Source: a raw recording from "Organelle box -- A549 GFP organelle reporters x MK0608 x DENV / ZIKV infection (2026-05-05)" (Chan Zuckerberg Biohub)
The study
Live A549 human lung adenocarcinoma cells, each well carrying one GFP organelle marker and one mCherry virus reporter, are imaged with or without dengue or Zika virus, and with the viral genome replication inhibitor MK-0608 or its solvent DMSO.

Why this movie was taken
It is one of many fields collected across conditions, not chosen for what it shows. This well received Zika virus and DMSO; uninfected wells with DMSO or 30 µM MK-0608 were filmed with the same marker. Top left: GFP-TOMM20 (mitochondrial outer membrane), maximum projection, which may not span the cells' depth. Top right: label-free phase, one plane. Bottom left: mCherry pAL17, a ZIKV translocation sensor; from general knowledge, not the record, such sensors are anchored in the endoplasmic reticulum and move to the nucleus when cut by the viral protease. Bottom right: merge, GFP green, mCherry magenta. Spinning-disk confocal, 0.353 µm per pixel. Only 4 frames, at 0, 6, 12 and 18 h after the first; filming began a few hours after virus addition, dose not given. Cells may move, divide or detach unseen between frames. Gamma 0.7, fixed contrast; bright parts can saturate; no bleaching, drift or focus correction.

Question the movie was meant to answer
Do sensor distribution, mitochondria or cell appearance change over 18 h in the Zika-infected well, and if so, when and in which cells?

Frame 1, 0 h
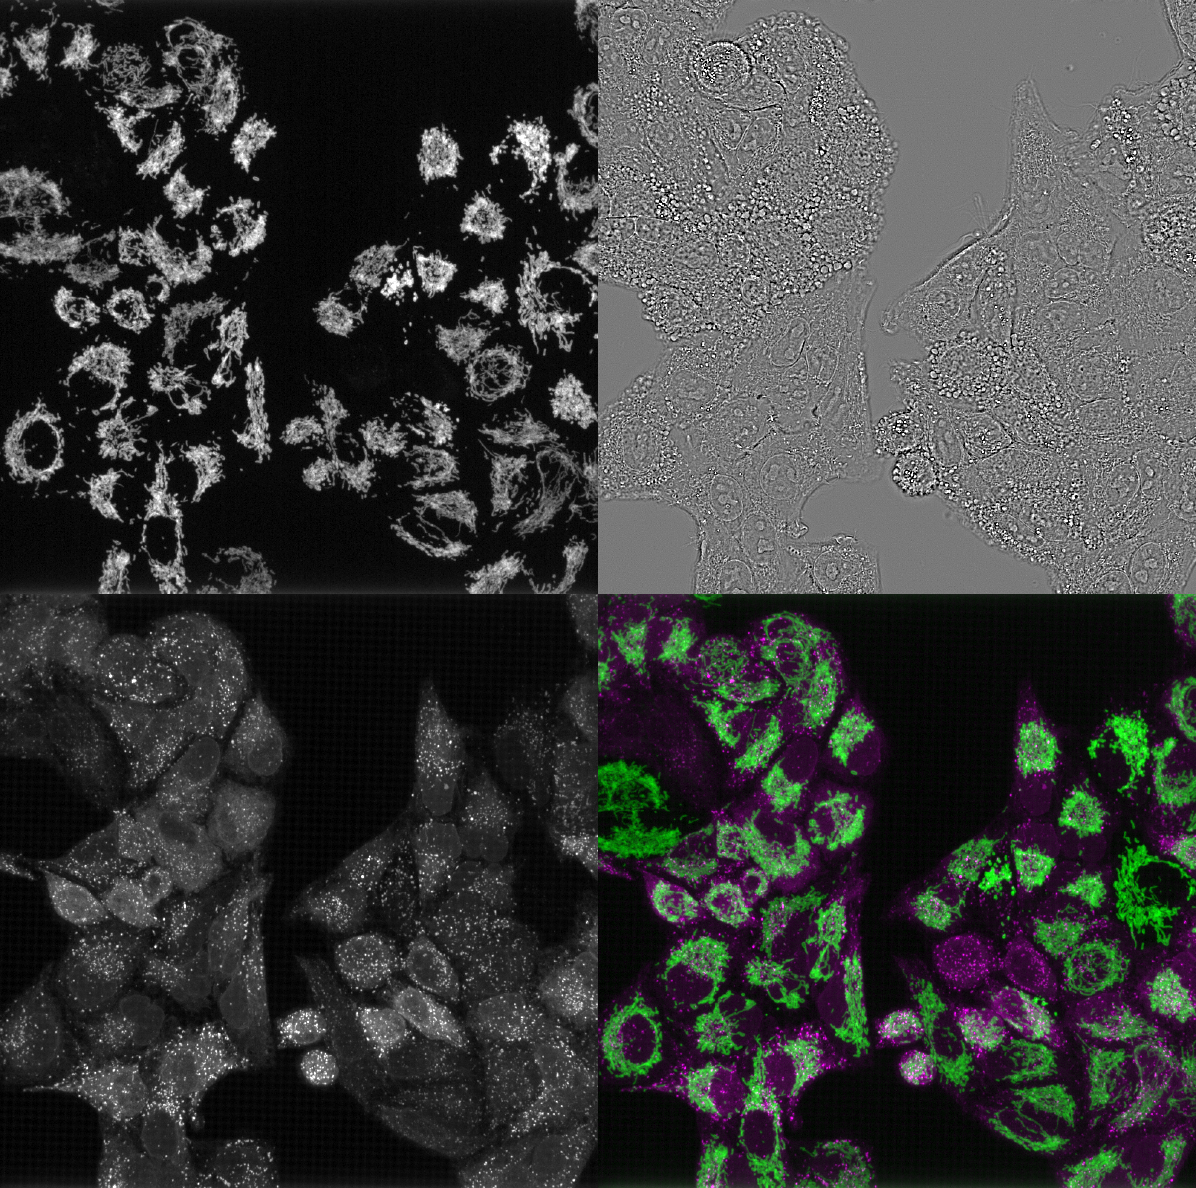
These A549 cells are epithelial tumour cells growing as adherent islands, and the experiment asks whether Zika virus takes over their cytoplasm during the next 18 h. Zika's RNA genome is translated at the endoplasmic reticulum, where its protease cuts the viral polyprotein and replication proceeds in remodelled membrane. The mCherry sensor should report that protease by leaving the ER for the nucleus, while GFP-TOMM20 outlines the mitochondria, which fuse, divide and move along microtubules. DMSO leaves replication uninhibited.

At this first time point, the cells show no clear sign of protease activity. The sensor is spread through the cytoplasm with many puncta, and no nucleus stands out as strongly filled; the puncta may be mCherry gathered in lysosomes, since it resists acid and degradation. Expression differs between cells, and a few sensor-positive cells have little TOMM20 signal, so each cell needs its own baseline.

Most cells keep tubular mitochondria clustered around or beside the nucleus. One cell in the right-hand island instead holds bright, swollen-looking fragments, suggesting local stress. Most cells are spread, though many are packed with refractile vesicles or droplets, and two at the island's edge are rounded, either dividing, loosely attached or unwell. So early after virus addition, such features cannot be assigned to infection.

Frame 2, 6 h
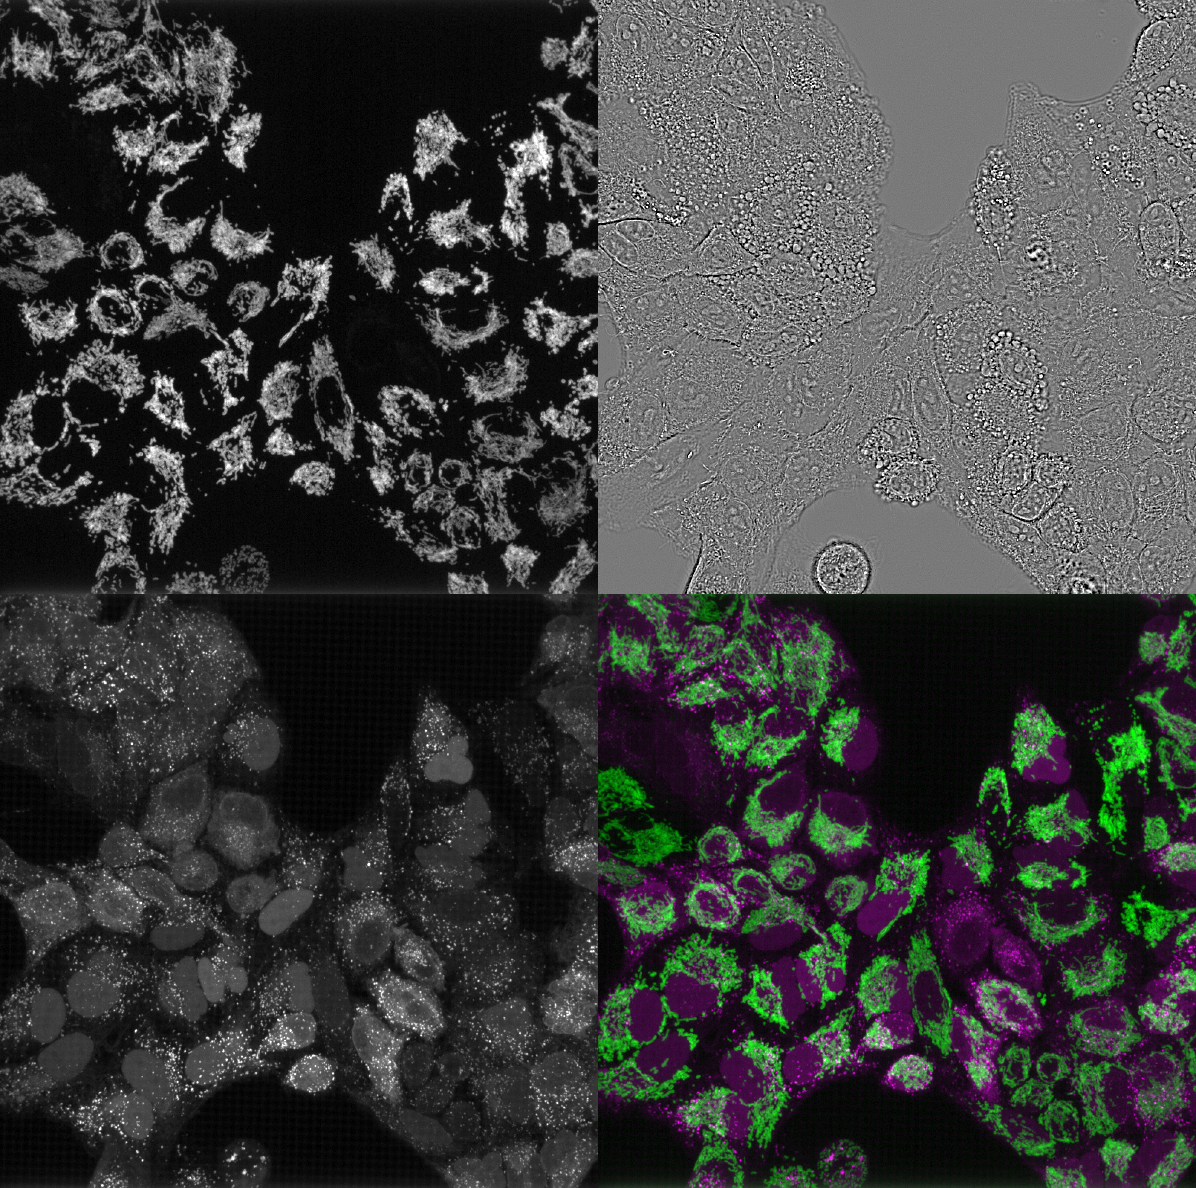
Many cells now appear to contain active Zika protease: the mCherry sensor fills smooth oval nuclei, brighter than the surrounding cytoplasm. That would follow if viral RNA has been translated at the ER and the new protease has freed the sensor for nuclear import. The switch occurred within these 6 h and is most obvious in the left-hand island, the cells bridging the gap and one at the right-hand island's tip. A few nuclei already looked faintly filled at 0 h, so early cleavage or baseline leak is possible there. Other cells, including a bright one near the centre, keep a darker nucleus, suggesting later or no infection, or weak cleavage.

Mitochondria in most cells remain short tubules beside or around the nucleus, in sensor-filled and unfilled cells alike, so no shared mitochondrial collapse accompanies the switch. Cells have also spread and joined the islands, so infection has not stopped migration. One newly rounded cell with scattered mitochondria may be dividing or detaching.

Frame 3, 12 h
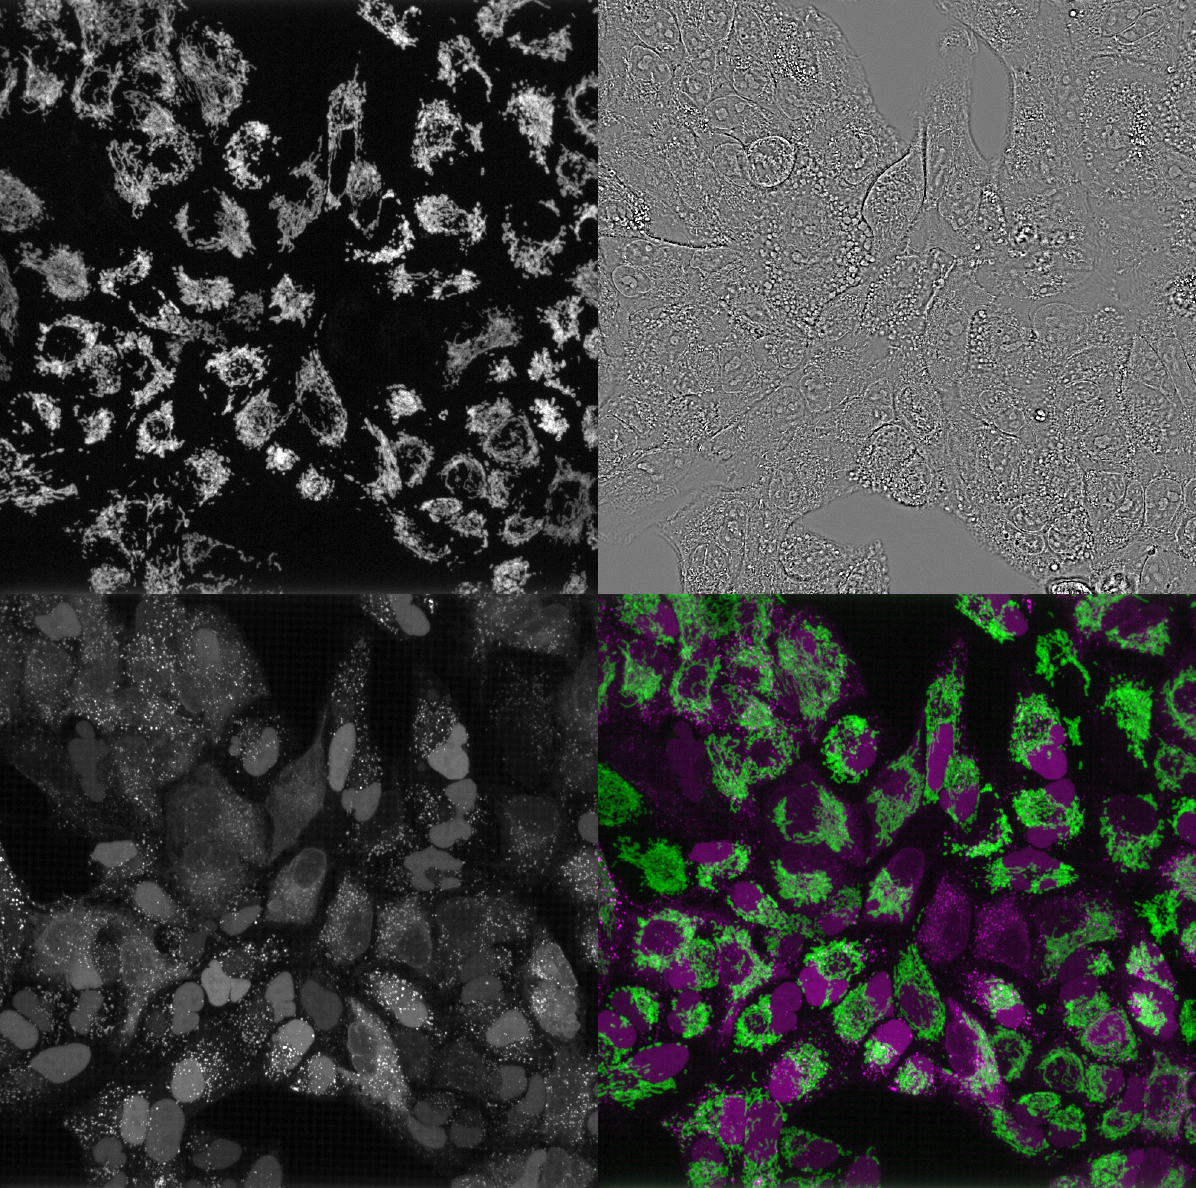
Zika protease activity has probably spread to more cells and continued in those already switched. More nuclei across the lower field and right-hand island are now filled with the mCherry sensor; in clearly filled nuclei it is about five times brighter than in the surrounding cytoplasm, against about twice at 6 h, as expected if cleavage keeps draining the ER-held pool. Late switching could reflect slower replication or secondary infection, which this spacing cannot separate. The upper-left island lags, but at least two of its nuclei are now clearly filled, and a few central cells still hold much sensor in the cytoplasm.

Several filled nuclei are indented or lobed. In A549 cells Zika replication complexes gather on one side of the nucleus (PMC13288479) and might press on it, but lobed nuclei also occur in the uninfected wells and filling makes outlines easier to see.

Mitochondria are badly fragmented in a few cells. One central cell with a dim nucleus holds round fragments; it lies near the place of the fragmented cell at 0 h and may be the same one. Cells near the right edge, one with a filled, lobed nucleus, have ring-like, swollen forms. Yet an elongated cell with a bright nucleus keeps long tubules, so fragmentation does not simply follow the sensor. Cells continue closing the gap, without widespread rounding. The rounded cell at the lower edge has respread, divided or left, and another has rounded in the upper-left island.

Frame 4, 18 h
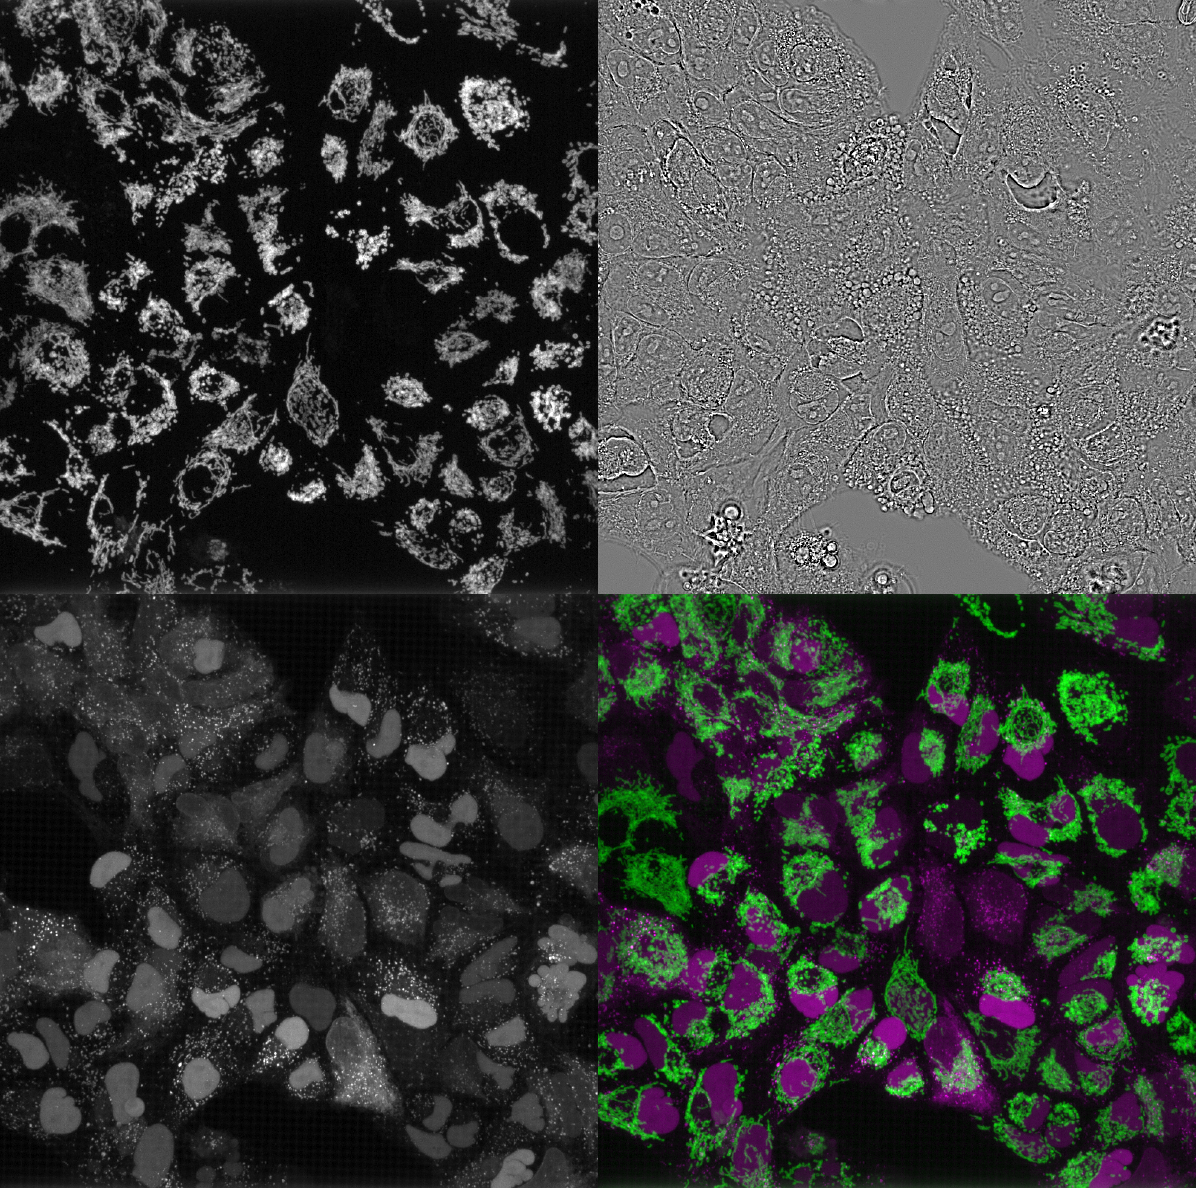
Sensor cleavage has probably now reached the laggards: several central cells that held sensor in the cytoplasm at 12 h have filled nuclei, as do more in the upper-left island. Clearly filled nuclei now hold about eight times the sensor level of their cytoplasm. A few central and lower-edge cells still keep much of it outside, so the switch is widespread but unsynchronised.

Many filled nuclei are kidney-shaped or lobed, and in some the mitochondrial cluster lies beside the notch. This fits a perinuclear viral membrane compartment pressing on the nucleus, though no marker shows it.

Mitochondria form round, swollen fragments in somewhat more cells. A central cell with a weakly filled nucleus remains severely affected, as at 12 h, while near the right edge swollen mitochondria accompany brightly filled nuclei that have become multilobed. Other bright-nucleus cells keep tubules, so this damage is not a simple readout of protease activity; stress or calcium overload may contribute.

Smooth, crescent-edged pockets have appeared in phase, several beside filled nuclei and at least some dark in both fluorescent signals; they could be vacuoles or spaces opening between retracting cells. Refractile, blebbed bodies, probably dying cells, are now prominent at the lower edge and far right, where smaller clumps were already present at 12 h. Vesicle-packed cells persist but were common from the start and occur in uninfected wells, so they do not signal infection. Most cells remain attached and have largely closed the upper gap. Isolated refractile bodies occur in uninfected wells too, so these few deaths cannot be pinned on Zika.

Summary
Zika virus translates its genome at the endoplasmic reticulum, where the new viral protease should release the mCherry sensor to enter the nucleus; a similar ER-anchored reporter behaves this way in dengue infection (PMC9640912). At 0 h the sensor lay mainly in the cytoplasm, with many puncta, and most mitochondria were tubular. By 6 h it filled many nuclei, especially in the left-hand cells and those bridging the gap. By 12 h more nuclei had filled, including at least two in the upper-left island; by 18 h several central laggards and more upper-left cells had joined them. In clearly filled nuclei the sensor was about 2, 5 and 8 times the cytoplasmic level at 6, 12 and 18 h. Cells switched asynchronously, perhaps through different viral doses, replication rates or secondary infection.

Mitochondria did not collapse together. Many cells kept tubules throughout, while clumped, swollen and round forms became modestly more common at 12 and 18 h. Many filled nuclei were indented or lobed. Cells kept migrating and largely closed the upper gap. Small refractile clumps were present before 18 h, but blebbed, probably dying cells became prominent then.

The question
Yes for the sensor, partly for the rest. Nuclear filling is evident by 6 h, spreads and brightens by 12 h, and reaches most but not all cells by 18 h, with the upper-left island lagging. A second field of the infected well fills later and less completely, whereas the uninfected fields examined, with DMSO or MK-0608, show no comparable spread of bright nuclei over 18 h. Sensor relocation is therefore infection-associated, and viral protease is its likely cause. Only one well per condition was compared, and MK-0608 was given only to uninfected cells, so dependence on viral replication is untested. Mitochondria change later and unevenly; the share of short fragments rises slightly in both infected fields, but one uninfected field overlaps that rise, and one cell was already fragmented at 0 h. Vesicle-packed cells, lobed nuclei and isolated refractile bodies also occur without virus, so none alone shows infection. Six-hour gaps prevent exact timing and secure tracking.

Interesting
1. Many sensor-filled nuclei are kidney-shaped or lobed, some with mitochondria beside the notch. In A549 cells Zika replication complexes gather on one side of the nucleus (PMC13288479), so a viral compartment may be pressing there. The shapes are clear, but an increase over time is not: uninfected nuclei can be lobed, and filling itself reveals outlines. Confidence in the cause is low to moderate. Test with dsRNA and ER staining, and a nuclear marker in infected and control wells.

2. At 18 h, phase shows several smooth crescent-edged pockets, some beside filled nuclei and at least some dark in both fluorescent signals. None as clear was seen in the uninfected fields checked. They may be ER-derived vacuoles, as reported in other Zika-infected cells (PMC6971992), or spaces between retracting cells. Confidence is low. Test with ER-lumen and membrane markers and z-stacks.

3. One central cell has severely fragmented mitochondria at 12 and 18 h but a weakly filled nucleus. A fragmented, low-sensor cell occupied nearly the same place at 0 h, so its damage may predate the switch. Near the right edge, by contrast, swollen mitochondria accompany bright, multilobed nuclei, while other bright cells keep tubules. Damage may therefore have more than one cause. The mismatch is fairly certain, its meaning is not. Test by tracking cells at short intervals, with membrane-potential dye and endpoint viral-antigen staining.

